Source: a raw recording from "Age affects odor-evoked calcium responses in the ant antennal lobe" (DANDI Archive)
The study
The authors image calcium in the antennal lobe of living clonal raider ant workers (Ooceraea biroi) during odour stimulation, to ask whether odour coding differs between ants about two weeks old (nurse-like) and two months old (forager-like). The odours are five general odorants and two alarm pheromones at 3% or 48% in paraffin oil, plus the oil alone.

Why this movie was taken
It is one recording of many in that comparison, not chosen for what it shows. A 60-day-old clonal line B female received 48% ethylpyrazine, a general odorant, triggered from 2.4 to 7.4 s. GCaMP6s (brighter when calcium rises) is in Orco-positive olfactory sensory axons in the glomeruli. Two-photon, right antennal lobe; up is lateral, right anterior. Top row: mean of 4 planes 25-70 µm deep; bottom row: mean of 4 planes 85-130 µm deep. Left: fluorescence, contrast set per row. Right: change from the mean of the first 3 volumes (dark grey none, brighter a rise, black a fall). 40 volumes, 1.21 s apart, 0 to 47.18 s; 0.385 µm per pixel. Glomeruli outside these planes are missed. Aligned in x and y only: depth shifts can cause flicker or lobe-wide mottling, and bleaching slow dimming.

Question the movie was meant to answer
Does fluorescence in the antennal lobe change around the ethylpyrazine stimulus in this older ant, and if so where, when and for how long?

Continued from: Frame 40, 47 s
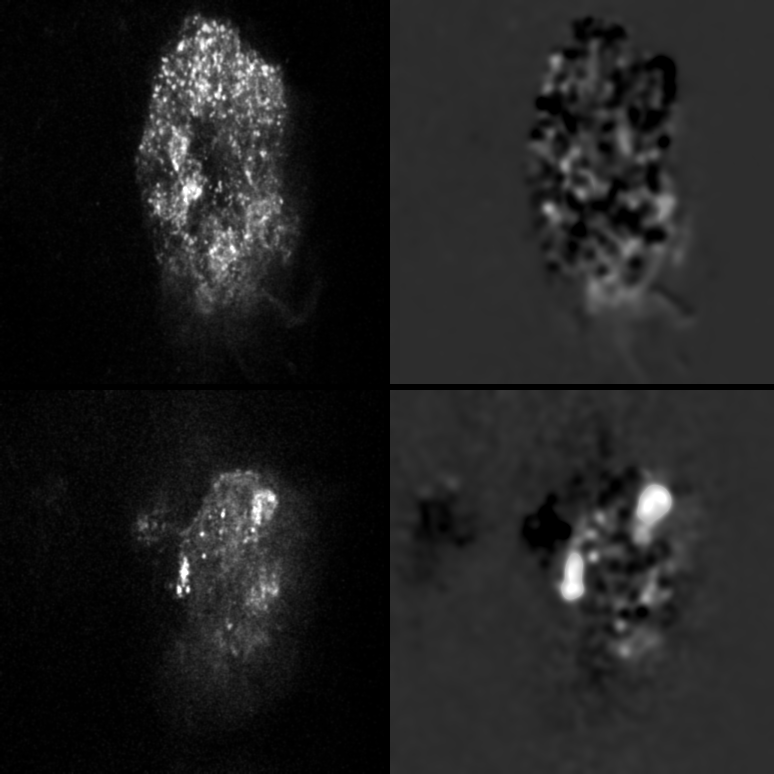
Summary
Orco-positive sensory axons carry odour signals from the antenna into the antennal lobe, where axons sharing a receptor are expected to meet in one glomerulus. GCaMP6s here reports calcium in those axons, not lobe output. The axons were steady until 2.4 s. From about 3.6 s, with the largest jump by 4.8 s, the lobe shifted in depth, producing scattered rises and falls and dimming the posterior tethered cluster. Against this, axons in one compact anterolateral deep patch brightened from about 4.8 s, clearly by 6 to 7.3 s, during ethylpyrazine delivery, and reached nearly four times baseline by 9.7 s. They stayed high to 47 s, with a posteromedial tail whose extent partly followed tissue position. A weaker response, about 50 to 80% above baseline, appeared by 8.5 s in the mid-deep lobe near its anterior side and also lasted. From about 30 to 31 s a third group, at the deep lobe's posterior margin, brightened in place, formed a rod by 35 s and climbed to about 40 s. Both halves of the rod dimmed together at 41 s and recovered by 46 s, probably because the lobe moved. Shallow terminals mostly changed with movement. The lobe never fully regained its starting depth, so no time course here is purely calcium.

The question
Largely answered for where and when, not for how long. Fluorescence rises around the ethylpyrazine pulse in this older ant, most convincingly in one deep anterolateral glomerulus, perhaps two, and more weakly in a mid-deep glomerulus near the anterior side. The frames from 4.8 to 9.7 s show the onset, and those at 10, 22, 33 and 47 s show persistence while other tissue shifts. Another ethylpyrazine recording from this ant shows both sites brightening in the same places on the same schedule, with little early movement of the shallow lobe, and both still high at 47 s, so neither the rise nor most of the plateau is likely to be displacement. Duration is unresolved: the signal lasts at least 40 s after odour offset, and only the anterolateral core weakens slightly, by perhaps a fifth of its greatest rise. The mid-deep glomerulus also brightens to 4-methyl-3-heptanol in this ant, so its response may not be specific. No oil-only recording was examined, so solvent or airflow responses are not excluded. The posterior rod, below baseline at 22 s and clear at 33 s, is too late to count as a simple odour response. Sparse input is the best reading for the planes shown, but glomeruli outside them, or weak responses masked by movement, could be missed. One recording cannot address age.

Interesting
1. The anterolateral axons show no clear recovery. Purified GCaMP6s loses half its signal within about 0.8 s at 20 °C (PMC5138832), so retained odorant, prolonged receptor firing or slow calcium clearance must be considered. Receptor-neuron axons in Drosophila also show calcium changes that outlast the odour (PMC5960692). I am confident of the rise and fairly confident it is sustained, because the ant's other ethylpyrazine recording shows the same plateau, but not of its full length. Longer recordings, shorter and weaker pulses, measured odour clearance and a calcium-insensitive second label would test this.

2. The posterior-margin axons rise over 20 s after the odour. The same terminals were faintly visible at 0 s and fell below baseline at 10 and 22 s, so the lobe's return could restore some signal, but the rod ends nearly three times above its starting brightness while the neighbouring cluster stays dim. This site brightens during a 4-methyl-3-heptanol pulse in the same ant, so its axons can be driven by odour, yet no such late climb occurs in the ant's other ethylpyrazine recording. A stray odour, delayed or spontaneous receptor firing are possible; confidence that it is calcium is fairly high, that it relates to the pulse low. Repeated odour, oil-only and no-stimulus trials, with antennal recordings, would show whether it is linked to odour.

3. The lobe shifts shortly after odour onset and stays displaced. This could be a motor or haemolymph-pressure reaction to odour or airflow, or coincidence: the shift at this moment is much smaller in this ant's other ethylpyrazine recording and in two other older ants given the same odour. I am confident of the movement, not its cause. Filming muscles during odour and oil-only trials would test it.

